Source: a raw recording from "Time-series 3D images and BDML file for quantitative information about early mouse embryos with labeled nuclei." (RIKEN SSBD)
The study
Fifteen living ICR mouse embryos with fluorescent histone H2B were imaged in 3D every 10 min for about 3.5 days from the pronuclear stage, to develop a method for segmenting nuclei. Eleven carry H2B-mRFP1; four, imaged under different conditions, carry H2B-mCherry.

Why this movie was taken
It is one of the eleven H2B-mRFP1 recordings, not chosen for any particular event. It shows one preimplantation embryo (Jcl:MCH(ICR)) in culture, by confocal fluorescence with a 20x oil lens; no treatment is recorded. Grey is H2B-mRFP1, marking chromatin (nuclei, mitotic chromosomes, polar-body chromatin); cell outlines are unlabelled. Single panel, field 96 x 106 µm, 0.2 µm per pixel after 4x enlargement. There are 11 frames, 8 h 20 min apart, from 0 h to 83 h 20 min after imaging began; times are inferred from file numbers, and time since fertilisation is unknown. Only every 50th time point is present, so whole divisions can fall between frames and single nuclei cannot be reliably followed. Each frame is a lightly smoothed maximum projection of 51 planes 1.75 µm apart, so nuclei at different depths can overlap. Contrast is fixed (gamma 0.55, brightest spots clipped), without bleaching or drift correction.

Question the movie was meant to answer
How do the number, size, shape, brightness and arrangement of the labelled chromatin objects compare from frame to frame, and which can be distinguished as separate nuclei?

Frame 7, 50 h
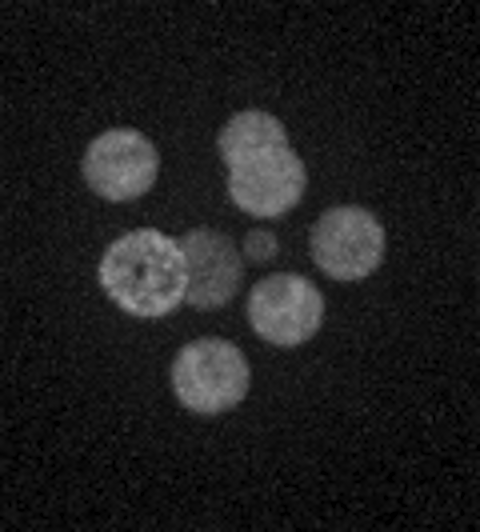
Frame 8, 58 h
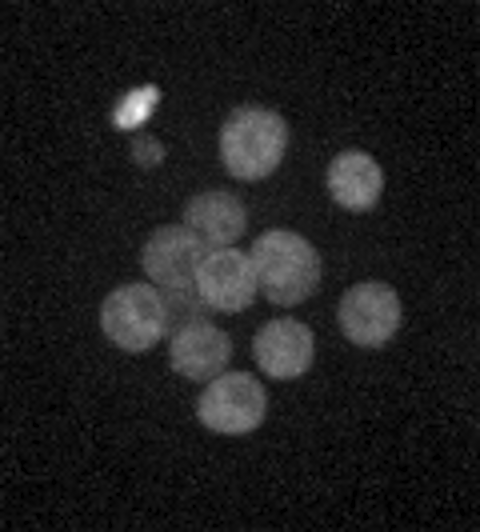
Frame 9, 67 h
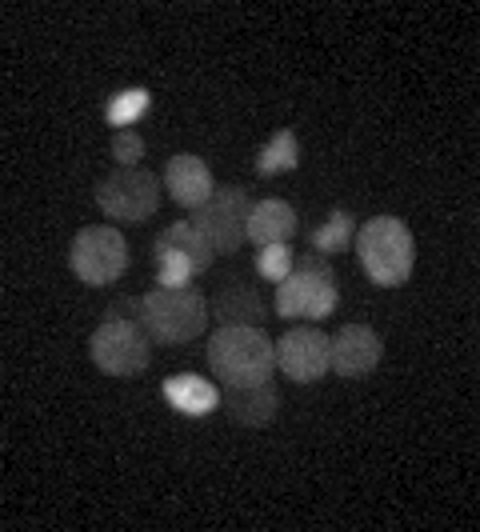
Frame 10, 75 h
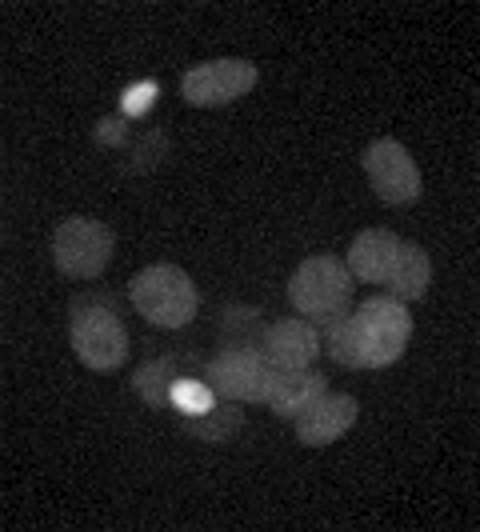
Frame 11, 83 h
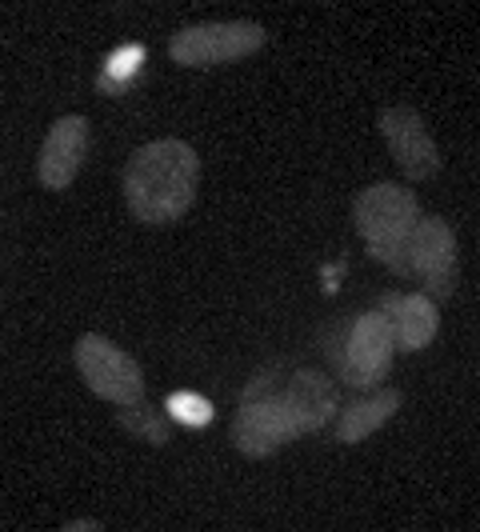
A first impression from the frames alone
One compact chromatin body lasts at least 25 h without dividing, decondensing or fragmenting. Seen: the body is bright and slightly two-lobed at 58 h, then a smooth, similarly sized oval with nearly the same tilt through 83 h. Known: an unperturbed mitosis at this stage takes far less than 25 h, and classical apoptosis usually breaks chromatin into pieces within hours. Neither ordinary mitosis nor ordinary apoptosis fits well. Inference: a blastomere may have failed during the 8-to-16-cell round and stayed mitotically arrested, or died by a non-fragmenting route and was not cleared. Frames are 8 h apart, so continuity rests on matching position, tilt and its neighbour.

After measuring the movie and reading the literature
Two dense, dead-looking nuclei persist in an embryo
In one mouse embryo developing a cavity, two small, dense, very bright lumps of chromatin keep nearly the same size and tilt in every sampled frame, one for 25 hours and one for 17 hours, most likely dead cells that were not cleared rather than cells stuck dividing.

What cannot be tested comes first. There is no label for death, membrane, nuclear envelope or mitosis, and only every 50th time point as a projection. Cause and mechanism are inference.

What is seen is solid. At 58 h a bright, elongated chromatin body appears at the embryo's upper left. It was not there at 50 h. It is present in 4 of 4 frames to 83 h, about 7 x 4 um, with its axis settling at -49 to -50 degrees. A second body, missed by the first reader, is present lower down in 3 of 3 frames from 67 h, about 7.5 x 5 um. Meanwhile the embryo forms a cavity. Real mitoses vanish within one frame.

Continuity is less certain than the picture suggests. Successive images of each body match at 0.93-0.99, but unrelated compact bodies reach 0.94 when freely rotated. Only the 75-83 h match is distinctive. Before that, size, tilt and place carry the argument. Projection could place separate objects at different depths at one spot, or hide depth movement; it would not itself make a bright compact object. Sparse sampling could conceal replacement or brief decondensation between frames. Saturation and repeated frames are excluded.

The ordinary reading is two dead or dying cells with collapsed chromatin, not cleared. In fixed mouse blastocysts, dead cells with condensed chromatin are common, about 9-10% of apoptotic nuclei lie extruded, and some persist. That is the nearest known result; only the sampled minimum duration is added here, for two bodies in one embryo. The upper body lies outside the projected outline of the other nuclei (14.8 down to 0.9 um), as an extruded cell would. The lower does not (1.8-8.2 um inside), so extrusion is not claimed for it. Neither visibly fragments, which apoptotic nuclei usually do.

Mitotic arrest for 25 h is less likely but not excluded. Low nocodazole held early embryos for up to about 10 h, at younger stages; 4-to-8-cell embryos in nocodazole did arrest for long before fragmenting. The two-lobed first frame allows a failed division as trigger. Chromatin content failed its calibration and cell counting was indecisive. Polar-body origin was not checked in print.

Of three other movies, one, embryo03, has several late compact bodies, not individually followed; embryo10's change, and embryo08 has none that persist. The probable source paper calls embryos 3 and 10 abnormal and the other nine normal; its text, as read, does not mention these bodies. The 10-min stacks would settle the matter.

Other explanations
1. Blastomere in mitosis for 25 h: about 9%. For: first frame is elongated and two-lobed (9.6x5.0 um), at the 8-to-16-cell round. Against: constant tilt; arrest in low nocodazole reached only about 10 h in mouse zygote/2-cell work (PMC10965688), though that is another stage. Control embryos given nocodazole at 4-8 cells did show 'prolonged arrest' before fragmenting (PMC4820631), which partly helps this rival. Content proxy 40-61 (prolate) or 65-116 (oblate) against 213-304 for large and 111-118 for smaller interphase nuclei shows no full 4N set, but the proxy failed calibration.
2. Failed mitosis first, then death: a possible cause inside the 75%; untested.
3. Different condensed bodies or plates taking the place in turn between 58 and 75 h: about 5%. The patch match does not exclude it (control up to 0.94); equal size, tilt and place, and the one-frame loss of real mitoses, speak against it.
4. Polar body or maternal remnant: about 8%. For: lies beside a dim polar-body-like object, outside the hull. Against: no bright body before 58 h. Not checked in print.
5. Optical artefact or debris: about 3%.

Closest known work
Nearest: PMC8085119 (opened, passages). Same: condensed, uncleared dead nuclei in mouse blastocysts, some extruded, some persisting. Differs: fixed embryos, no duration per body. Left as new: only a minimum sampled duration for 2 bodies (25 h and 17 h) in one embryo.
PMC4820631 (opened, passages): live mouse chimeras; apoptotic ICM cells disintegrate and are engulfed; nocodazole controls arrested long, then fragmented.
PMC10965688 (opened, passages): weak checkpoint, arrest up to about 10 h.
PMC3123354 (opened, passages): anaphase about 90 min after envelope breakdown.
PMC5575028 (opened, passages): human cells excluded from blastocysts; genotyped.
PMC7618924 (opened, passages): mitotic slippage in 3 of 255 mouse trophectoderm divisions.
PMC6972754, PMC3329427 (opened, passages): H2B imaging of segregation and cleavage; no such bodies in passages read.
PMC7575569 (opened, passages): source; not discussed there.

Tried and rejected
Patch correlation as proof of identity: weakened by its control, since unrelated bodies reach 0.94. Rim position as a shared property: holds for the upper body, fails for the lower. Chromatin content: telophase daughters score 125-154 against 139-342 interphase in embryo08 but 24-40 against 61-172 in embryo05, so it cannot settle 2N versus 4N. Cell count at 58 h (about 12 interphase by eye; circle fits partly failed) cannot say whether a blastomere or a daughter was lost. Automatic segmentation merged nuclei. Polar-body literature search could not be run.

